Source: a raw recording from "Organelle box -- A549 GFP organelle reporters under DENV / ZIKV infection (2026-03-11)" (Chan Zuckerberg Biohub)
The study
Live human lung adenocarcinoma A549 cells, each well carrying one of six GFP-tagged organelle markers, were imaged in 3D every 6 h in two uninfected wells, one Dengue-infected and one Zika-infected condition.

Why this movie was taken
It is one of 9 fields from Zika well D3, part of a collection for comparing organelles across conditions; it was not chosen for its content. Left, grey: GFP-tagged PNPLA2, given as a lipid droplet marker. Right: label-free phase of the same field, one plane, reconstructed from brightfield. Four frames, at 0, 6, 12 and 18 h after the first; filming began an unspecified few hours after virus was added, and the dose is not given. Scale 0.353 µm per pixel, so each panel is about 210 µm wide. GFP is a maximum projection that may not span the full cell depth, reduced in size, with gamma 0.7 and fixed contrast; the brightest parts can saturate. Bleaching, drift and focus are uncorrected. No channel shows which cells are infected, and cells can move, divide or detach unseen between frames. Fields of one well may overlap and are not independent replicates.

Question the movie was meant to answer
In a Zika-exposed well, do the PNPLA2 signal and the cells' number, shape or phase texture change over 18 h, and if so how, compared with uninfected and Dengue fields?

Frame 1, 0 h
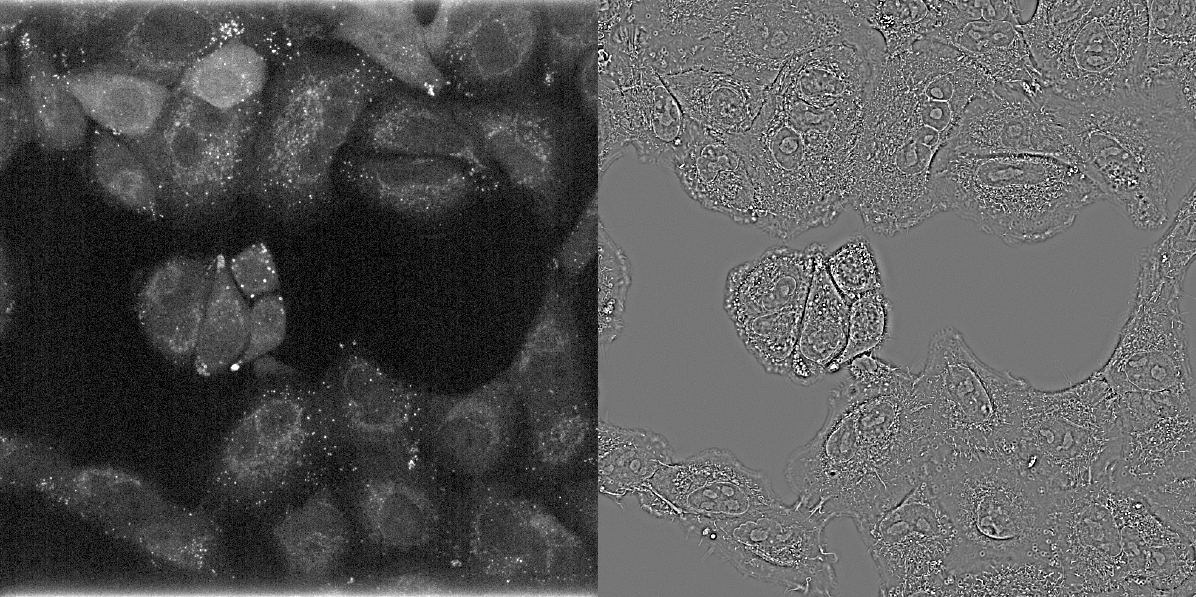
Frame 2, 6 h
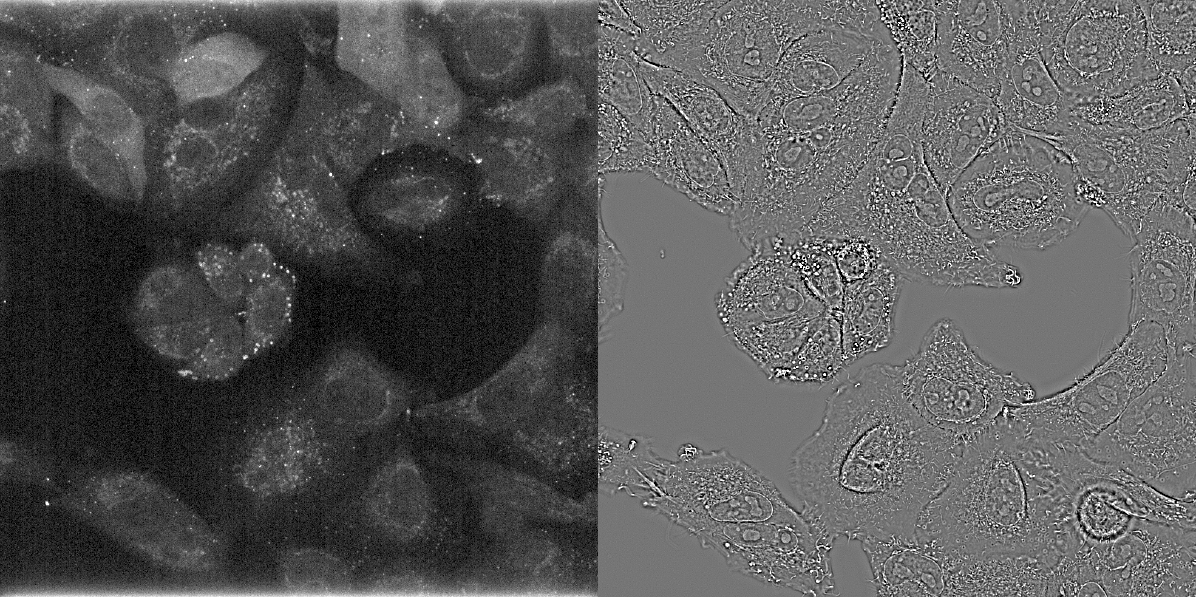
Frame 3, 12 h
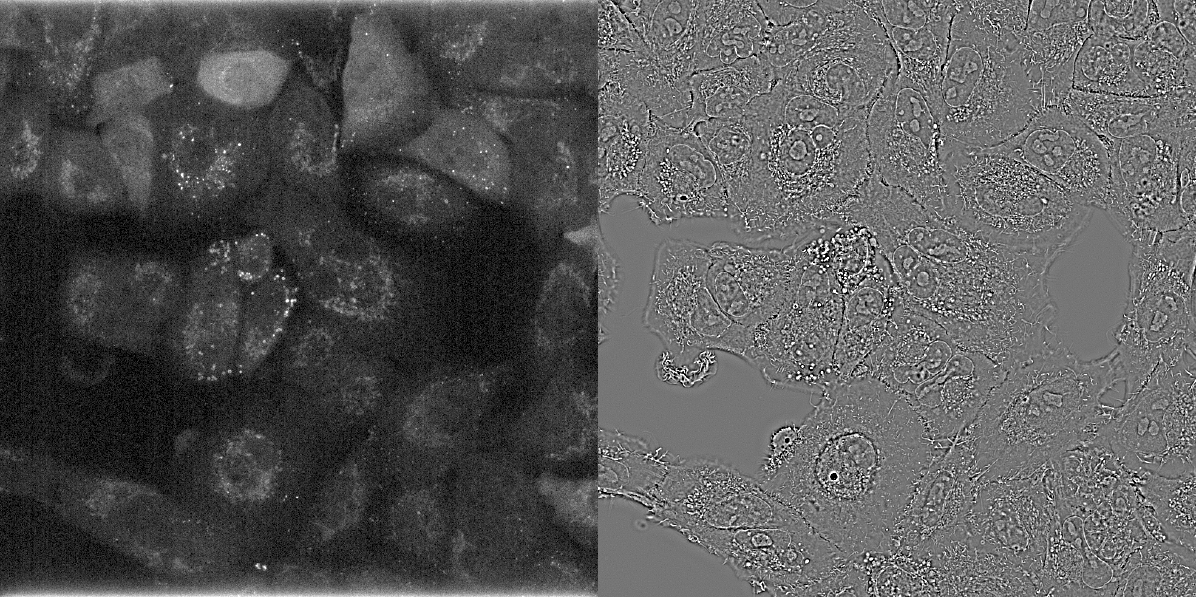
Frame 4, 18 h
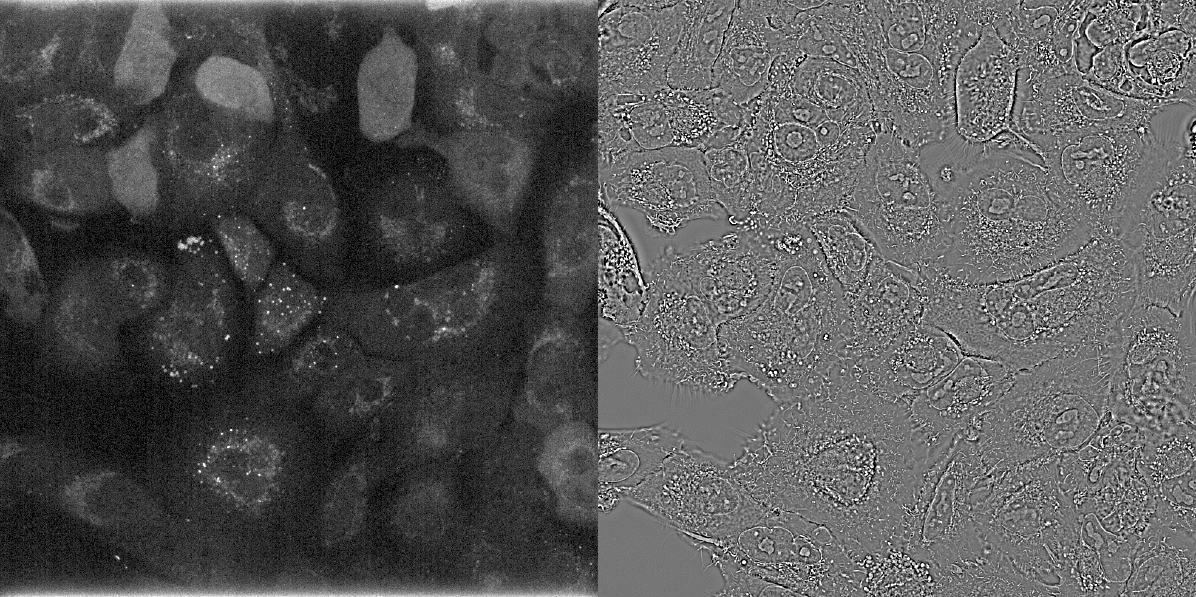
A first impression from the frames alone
Bright PNPLA2 puncta are lost early while cells keep spreading. Many spread cells carry PNPLA2 puncta from nucleus to margin at 0 h and clearly fewer at 6 h. The notes count about 620 falling to 340, then 270 at 18 h, while cell coverage rises. The diffuse signal does not fall in step, so bleaching alone is a poor explanation. The notes report a similar loss in another field of this Zika well and in one Dengue field, but a much smaller fall per covered area in uninfected fields. Lipolysis, lipase release from droplets or a shared virus response could cause it. The puncta also become broader after 0 h, so softer focus may explain much of it, and each virus has one well.

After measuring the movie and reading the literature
Fat-droplet enzyme dots drop in virus-exposed wells
In 3 of 3 virus-exposed fields opened (two Zika, one Dengue), lung cells had 38–61% fewer bright dots of a lipid-droplet enzyme after 18 hours, against 0 of 3 uninfected fields, but focus changes and differences between single wells are not ruled out and no infected cell was identified.

What could not be tested comes first: there is no infection stain, neutral-lipid dye, mock-inoculated replicate or 3D stack, so cause and mechanism stay open.

A549 cells carrying GFP-tagged PNPLA2, a triglyceride lipase, show bright dots on a diffuse background. In this Zika-well field the count falls 641, 394, 345, 321 over 18 h while cells spread. A compact colony is spared; outside it the count goes from 570 to 208. The first reader's observation is confirmed.

By 18 h counts fall in 3 of 3 virus-well fields (0.50, 0.62, 0.39 of the start) and in 0 of 3 uninfected fields (1.15–1.67). Two limits apply. Early loss holds for the two Zika fields only; Dengue at 6 h is 0.87 with an interval spanning 1, and the second Zika field partly rebounds. Per covered area, two uninfected fields also fall, to about 0.8, against 0.28–0.46 in virus wells. The replicates are wells: one Zika, one Dengue, two uninfected.

Bleaching is unlikely: diffuse signal is nearly steady and controls filmed at the same intervals keep their dots. Focus is the serious rival. By 18 h dots are broader in all three virus fields and in no uninfected field, phase contrast at dots climbs and tracks density, and the fall shrinks to 0.67–0.81 under a broad filter. Against it, blur of the measured size leaves 536 dots in the main field, well above 394; the second Zika field loses dots by 6 h without widening; and an uninfected field shows a similar phase shift while its count rises. So blur explains part. The maximum projection may not span the cell depth; a changed depth range could remove dots without blur and could have produced some or all of this.

The main field suggested that dots vanish first from thin cytoplasm, but the other two virus fields do not show that clearly, so I drop it as a general claim. Droplet consumption, lipase release and merging into fewer larger droplets would all fit; none was tested.

The direction is known: Zika lowers droplet number in fixed Huh-7 at 24 h, and a review lists decreases and increases by cell line, with no A549 entry for either virus. What would be new is a live PNPLA2 series in A549.

My judgement: a real exposure-linked change at about 45%, focus or depth about 25%, well handling about 20%. Next: recount in stacks across all 35 fields, then replicate and mock wells with lipid dye and viral antigen. Equal loss in mock wells or antigen-negative cells would refute it.

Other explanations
1. Focus or projection-range change in wells C3/D3, about 25%. For: mean phase contrast at bright-cytoplasm puncta, a focus read-out, rises in virus wells (ZIKV_7 25, 43, 48, 55; ZIKV_1 13, 20, 33, 35; DENV_6 13, 0, 23, 26), and dim-cytoplasm puncta go from ring-like to centred in both Zika fields; within virus fields it tracks density, r = -0.78, and over all six fields r = -0.69. Puncta are broader by 18 h in all three virus fields (0.84 to 0.98, 0.90 to 0.98, 0.84 to 0.97 px) and not in the uninfected (0.86 to 0.76, 0.88 to 0.86, 0.87 to 0.78). Blur of 0.7–0.9 px, more than measured, would match the counts. Against: matched blur explains about 43% of the 0–6 h and a third of the 0–18 h fall; un2_6 shifts 10 to 26 in phase contrast between 6 and 12 h while puncta rise 461 to 527; uninfected r = -0.20. A 24-point regression with time-by-group leaves a focus coefficient near zero, but focus and time are confounded, so it decides little. Larger surviving droplets would also broaden dots and raise phase contrast.
2. Well, medium or handling effect rather than infection (serum change, inoculum, plate position), about 20%. For: one well per virus; control handling not described. Against: two different virus wells agree, two uninfected wells agree. Untestable here.
3. Bleaching or dimming, under 5%. Dimming 0 h to 0.7 would give 356, but diffuse signal is nearly steady and controls at the same intervals do not lose puncta.
4. Spreading, division, cell exchange, about 5%: alters density, and most cells were not tracked; but absolute counts fall, and uninfected fields also spread. Virus fields did start more covered (0.61–0.71 against 0.54–0.60).
5. Regression from a high start: against, un2_4 starts highest (654) and does not fall; two of three virus fields did start higher than the other two controls.

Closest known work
Nearest, PMC7381349 (opened): fixed Huh-7, ZIKV, 24 h, LipidTOX with E-protein stain; fewer droplets per infected cell. Same direction; differs in cell line, dye, fixed endpoint, and infected cells identified.
PMC9667116 (opened): ZIKV in Huh7 at 24 h lowers droplet number, size and triglyceride through AMPK–ULK1 lipophagy; ATGL mRNA up 1.5-fold, ATGL protein unchanged.
PMC11051834 (review, opened): Table 1 lists DENV-2 decrease in Huh-7.5, HeLa, HepG2 but increase in BHK and leukocytes; ZIKV decrease in Huh-7.5, HeLa, astrocytes but increase in others. A549 appears for RSV and SARS-CoV-2, not DENV or ZIKV.
PMC11377701 (opened by keyword): abstract says droplets are degraded in dengue infection and ZIKV depends on triglyceride synthesis.
PMC9992922, PMC13162808 (abstracts only): ZIKV raises droplets in neural and trabecular meshwork cells, the opposite direction.
Left as new, if real: a live 18 h series of PNPLA2-GFP puncta in A549 for both viruses; none found in the searches made.

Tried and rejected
- Peripheral-first loss: suggested by the main field, but dim/bright 18 h ratios (0.29/0.48, 0.52/0.43, 0.23/0.27) do not repeat it; dropped as a general claim. Dim/bright is only a proxy; nuclei were not segmented.
- Low-threshold counts: equal in the inverted image, so noise.
- Phase high-frequency ratio as focus index: no trend; replaced by the phase profile at puncta.
- Blur and dimming simulations: measured blur explains part, not all.
- First coverage threshold overfilled; replaced.
- Folders other4 and other9 were visible but not read, to respect the five-movie limit.

